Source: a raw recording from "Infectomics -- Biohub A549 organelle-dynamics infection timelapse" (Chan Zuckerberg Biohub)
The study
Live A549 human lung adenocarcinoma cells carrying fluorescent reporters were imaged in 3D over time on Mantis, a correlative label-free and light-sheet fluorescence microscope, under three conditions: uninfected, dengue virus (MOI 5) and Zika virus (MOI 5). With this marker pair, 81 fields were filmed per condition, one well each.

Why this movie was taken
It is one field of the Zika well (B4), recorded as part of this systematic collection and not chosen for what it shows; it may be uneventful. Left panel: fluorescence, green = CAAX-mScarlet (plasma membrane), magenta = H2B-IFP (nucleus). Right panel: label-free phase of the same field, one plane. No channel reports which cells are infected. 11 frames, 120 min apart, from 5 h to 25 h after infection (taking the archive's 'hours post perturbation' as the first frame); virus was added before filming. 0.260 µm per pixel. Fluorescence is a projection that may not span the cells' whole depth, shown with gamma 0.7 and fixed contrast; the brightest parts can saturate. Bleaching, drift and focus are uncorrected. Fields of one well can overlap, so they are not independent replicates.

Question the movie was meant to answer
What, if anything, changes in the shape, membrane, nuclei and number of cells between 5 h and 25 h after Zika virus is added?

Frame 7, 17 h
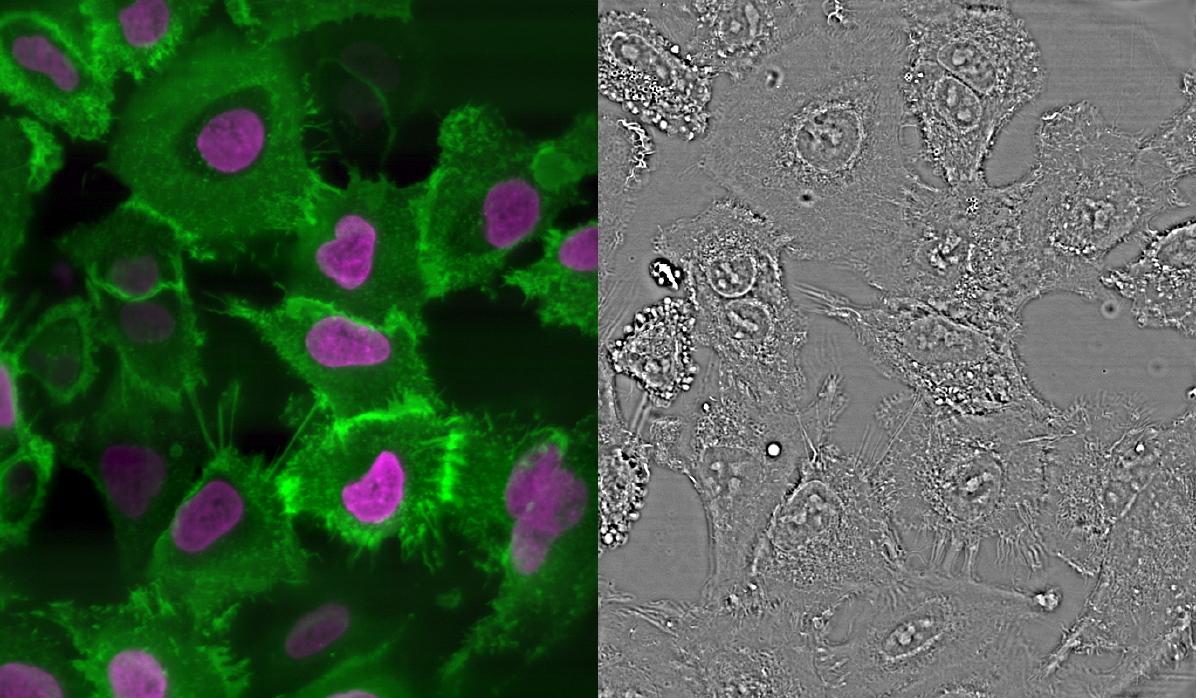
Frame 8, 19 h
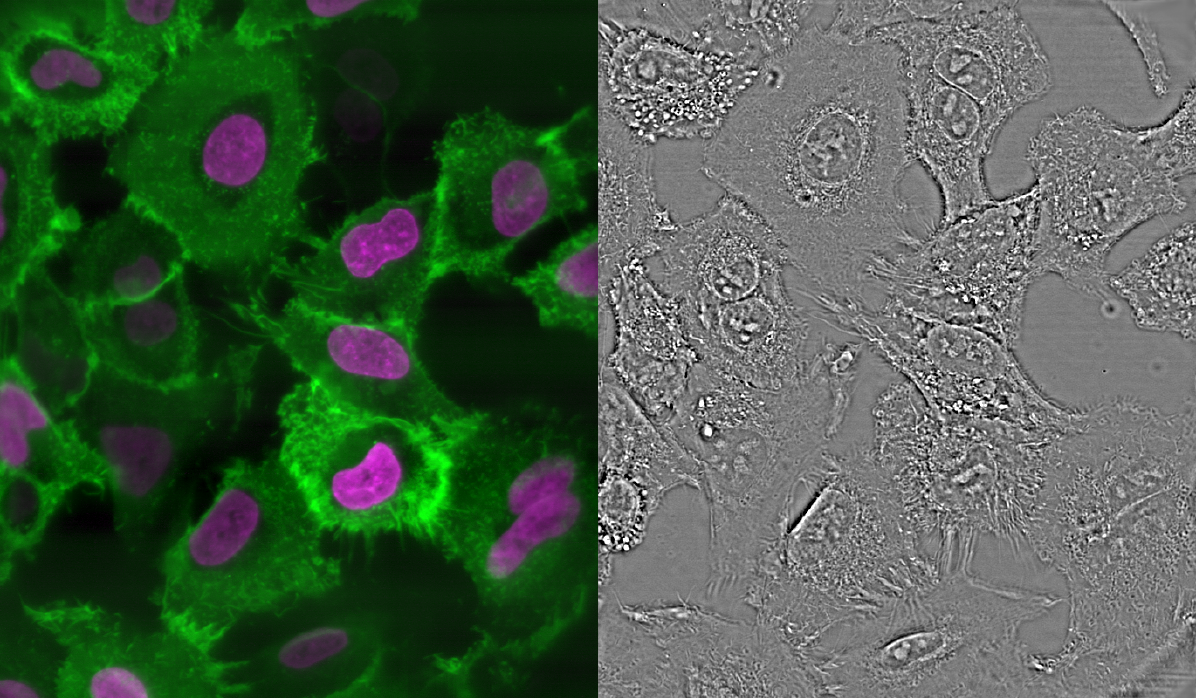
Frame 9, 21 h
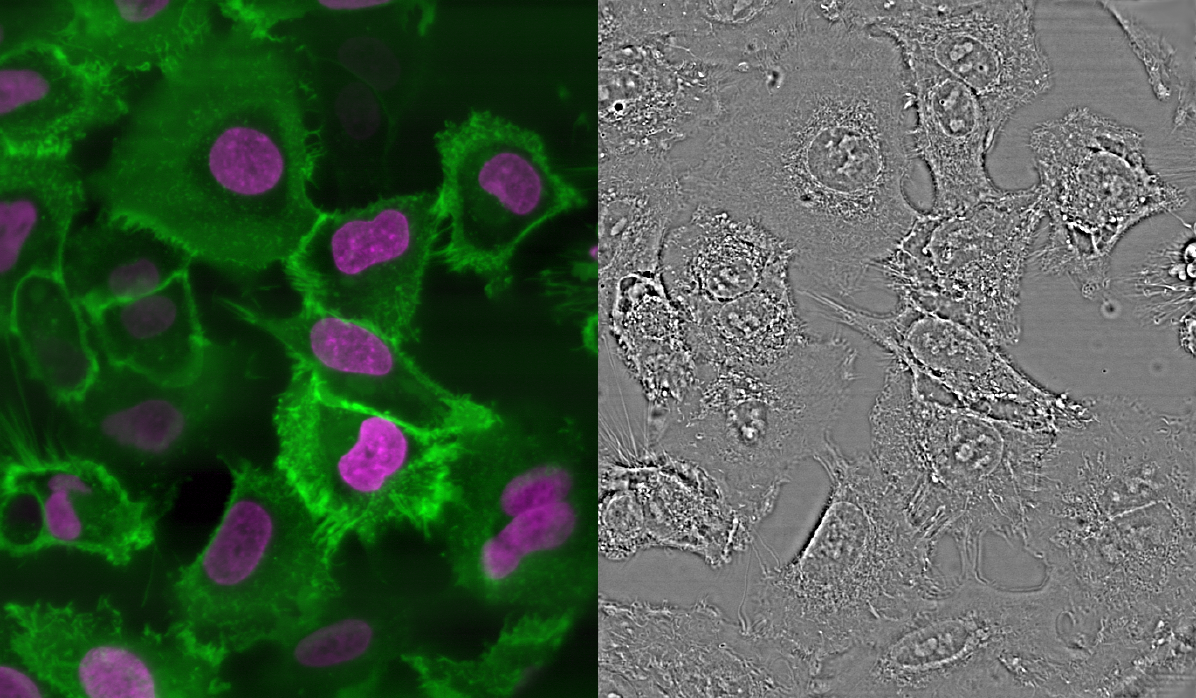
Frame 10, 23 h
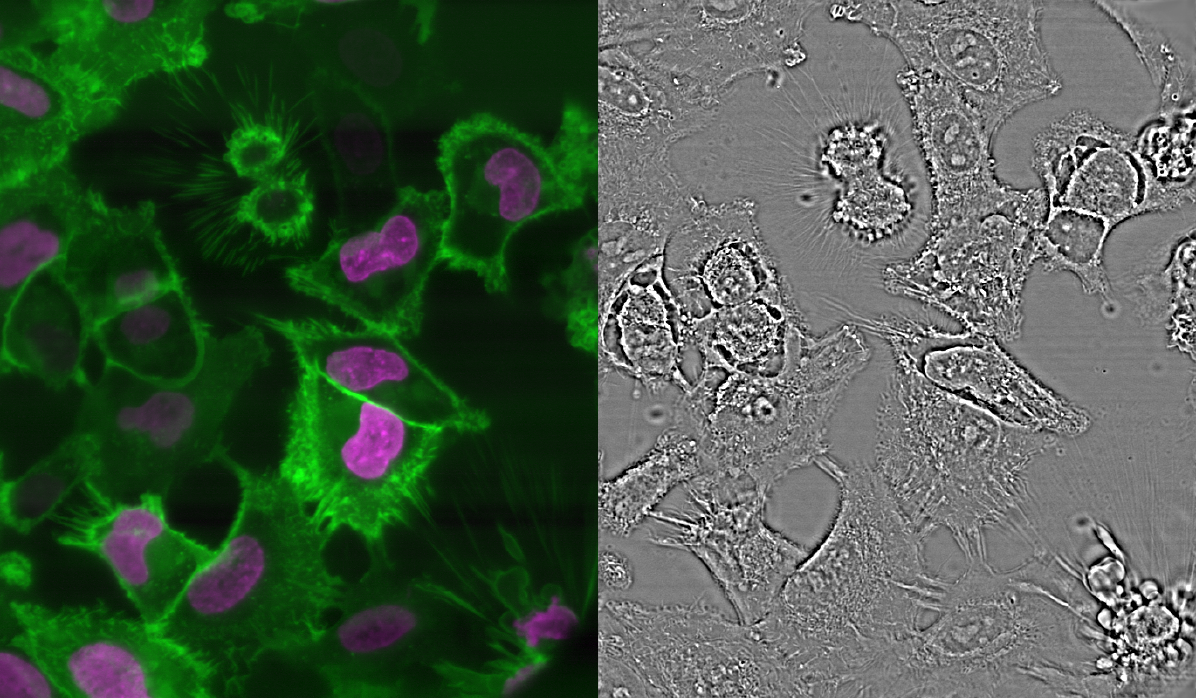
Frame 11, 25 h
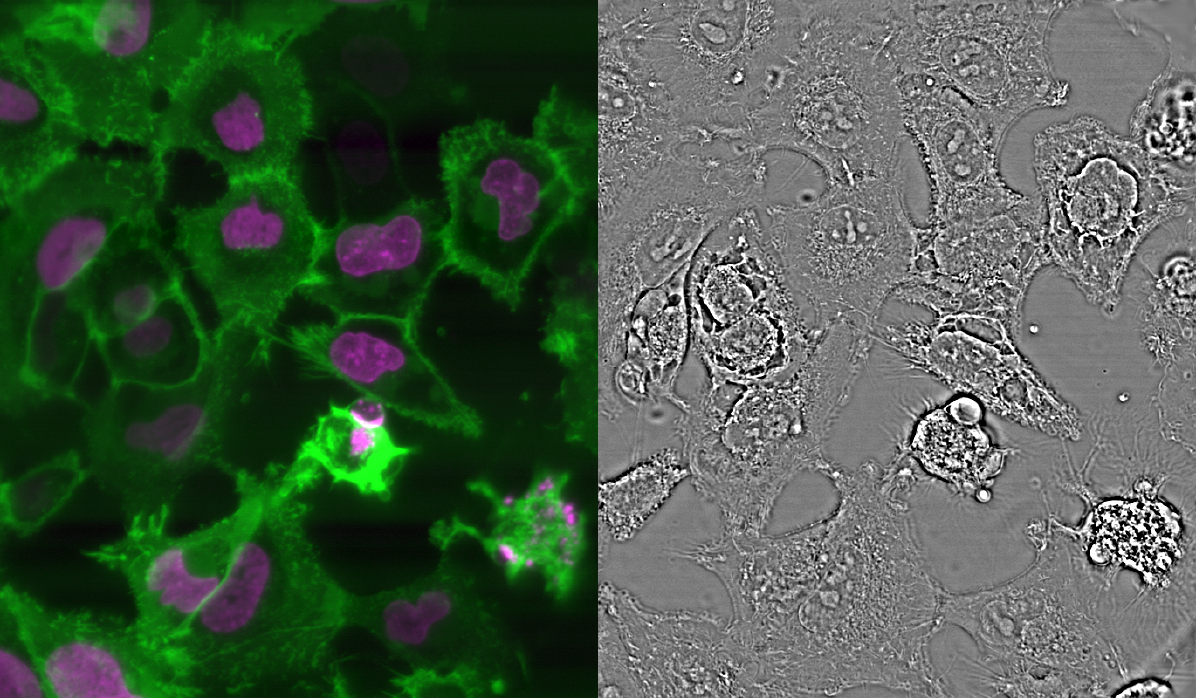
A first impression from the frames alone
One nucleus is indented progressively by a neighbouring perinuclear compartment. The nucleus of this cell is smooth and oval at 15-17 h. At 19 h it seems to carry a paler patch over its middle, at 21 h it has a notch, and at 23-25 h it is a deeply bent C shape. A sharp phase boundary around the nuclear region appears at 21 h and thickens by 23 h. If the 19 h patch is real, the dent starts before or together with the phase boundary, and it deepens steadily while the cell stays spread. Migration-driven lobing elsewhere in the field fluctuates instead. Flaviviruses are known to gather ER-derived replication membranes beside the nucleus within a rearranged cytoskeletal cage. A growing compartment pressing on the nucleus is therefore a plausible inference. Traction, a vacuole or a thickening cell could also do it.

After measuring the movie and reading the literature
One nucleus bends beside a round body
In a dish given Zika virus, one cell's oval nucleus became bent and lobed over about four hours beside a round membrane-marked body, while sharp gaps opened in its cytoplasm; whether that cell was infected, or the body caused the bend, was not tested.

The tests that would link this to Zika could not be run: there is no marker of infection, of ER, Golgi or centrosome, and no z-stack. What follows is one tracked cell.

That cell's nucleus does change shape. It is oval through 19 h (solidity 0.97-0.985) and bent at 23 h and 25 h (0.930 and 0.874; bay 2.4 and 3.0 um deep), at every threshold tried. The shallow notch at 21 h is visible but no larger in numbers than an edge irregularity at 17 h, so 'steady deepening' rests on two frames.

The first reader's sequence is not supported. The pale patch at 19 h is membrane-channel haze over a nucleus that is still a full oval in H2B. The phase change is already measurable at 21 h, when the measured bay is not. By 25 h clefts have also formed on the far side, which a single push from one side does not explain.

A round area of about 4-5 um radius lies in the bay. It has no contrast at 17 h, stands out from the darkest nearby cytoplasm at 19-25 h, yet is dimmer than a perinuclear ring at 23 h and brighter only at 25 h. Its radius does not measurably change. A growing compartment is therefore not shown. At 25 h phase draws one rounded contour around nucleus and area together.

Position, size and time are compatible with published Zika biology. In A549 cells replication vesicles collect on one side of the nucleus at the centrosome, and in living cells ER merges there into compartments of 50-300 um2. I saw no nuclear bending described in the passages I read, but these were not full readings and one key paper was unavailable.

By eye, 4 of about 26 nuclei in two Zika fields show smooth filled bays late in the film, against no clear case among about 41 in three uninfected fields and about 14 in one dengue field. The scoring was not blind, both Zika fields are one well, and one of the four was already folded at 13 h against neighbours. Automatic counts overlap between conditions: bays deeper than 3 um number 3 and 8 in Zika, 0, 3 and 6 in uninfected, 4 in dengue. An uninfected field has a bean-shaped nucleus at 5 h.

The 2D projection could exaggerate a fold or tilt and misplace the body in depth, though crisp edges over two frames make pure artefact unlikely. Stress-related lobing, an ordinary centrosome-side hollow and a viral centre all remain open. Blind scoring over all fields, with endpoint staining for dsRNA, ER, gamma-tubulin and vimentin, would decide.

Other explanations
1) Stress or early death with vacuolation and general nuclear lobing (35%). For: phase gaps come first in the numbers, cytoplasm darkens, far-side clefts at 25 h, dying cells in the field. Against: cell stays spread; main bay faces a discrete round area. 
2) Ordinary centrosome/Golgi-side nuclear concavity in a moving or contracting cell, unrelated to virus (30%). For: bean-shaped and lobed nuclei in uninfected cells. Against: no clear filled bay late in 3 uninfected fields, but few nuclei and unblinded scoring. 
3) Compression by a neighbour: unlikely for the target, whose bay faces its own cytoplasm; plausible for one C-shaped nucleus in the other Zika field. 
4) Empty vacuole making the dent: less likely, since the bay area is not darker than the vacuole-like spaces outside it, although it was dimmer than a perinuclear ring at 23 h. 
5) Projection or display: the projection can hide where the body lies in depth, and a tilted or folded nucleus could look bent in 2D. It explains the 19 h haze. It is unlikely to explain the whole outline change, which has crisp edges and holds across thresholds and two frames, but the z-stack was not available to test this.
These overlap and are not exclusive.

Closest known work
Nearest opened: PMC13288479 (passages). Zika and West Nile replication vesicles gather on one side of the nucleus in A549 cells, at the centrosome, with aggresome features. Same cell line and placement; fixed, stained cells with known infection; the passages returned do not describe a nuclear dent. 
PMC10754076 (opened, passages): live ZIKV-infected cells; ER clusters merge into perinuclear compartments of 50-300 um2. The area here (radius 4-5 um, roughly 50-80 um2) is at the low end; unlike theirs it was not seen to grow. 
PMC13517270 (opened): Zika compartment is a torus round the centrosome beside the nucleus and recruits ER and Golgi; no text match for nuclear indentation or deformation. 
PMC10766649 (opened, passages): SUN2 links nucleus and cytoskeleton and supports replication organelles; no returned passage on nuclear indentation. 
PMC5915449 (opened, one methods passage): abstract reports a perinuclear Zika factory in Vero cells. 
Cortese et al. 2017 (from memory) could not be opened. 
Left as possibly new: only the live timing of a nuclear bend beside such a region, in one unlabelled-for-virus cell.

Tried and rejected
Not runnable here: infection, ER, Golgi, centrosome or lamin markers; z-stacks; blind scoring over all 81 fields per condition. 
Automatic counts did not give a clean separation. Nucleus detections with isolated bays deeper than 2 um at 21-25 h: Zika 9/40 and 12/38; uninfected 0/37, 4/49, 7/38; dengue 6/42. Deeper than 3 um: Zika 3 and 8; uninfected 0, 3, 6; dengue 4; so the main field is no higher than one control. Many are touching nuclei, overlaps or a mitosis, and nuclei recur across frames, so no significance test was made. At 5-11 h one uninfected field had 12/38. The simpler solidity count likewise overlaps: below 0.90 at 19-25 h, Zika 10/54 and 17/53, uninfected 3/58, 6/66, 12/61, dengue 6/56. 
Bay-to-ring green ratio did not separate conditions. Phase texture of the body was not distinctive. A check failed and was rerun as a check. My first version said bay and body grew together; the radial profiles do not support that and it is withdrawn.

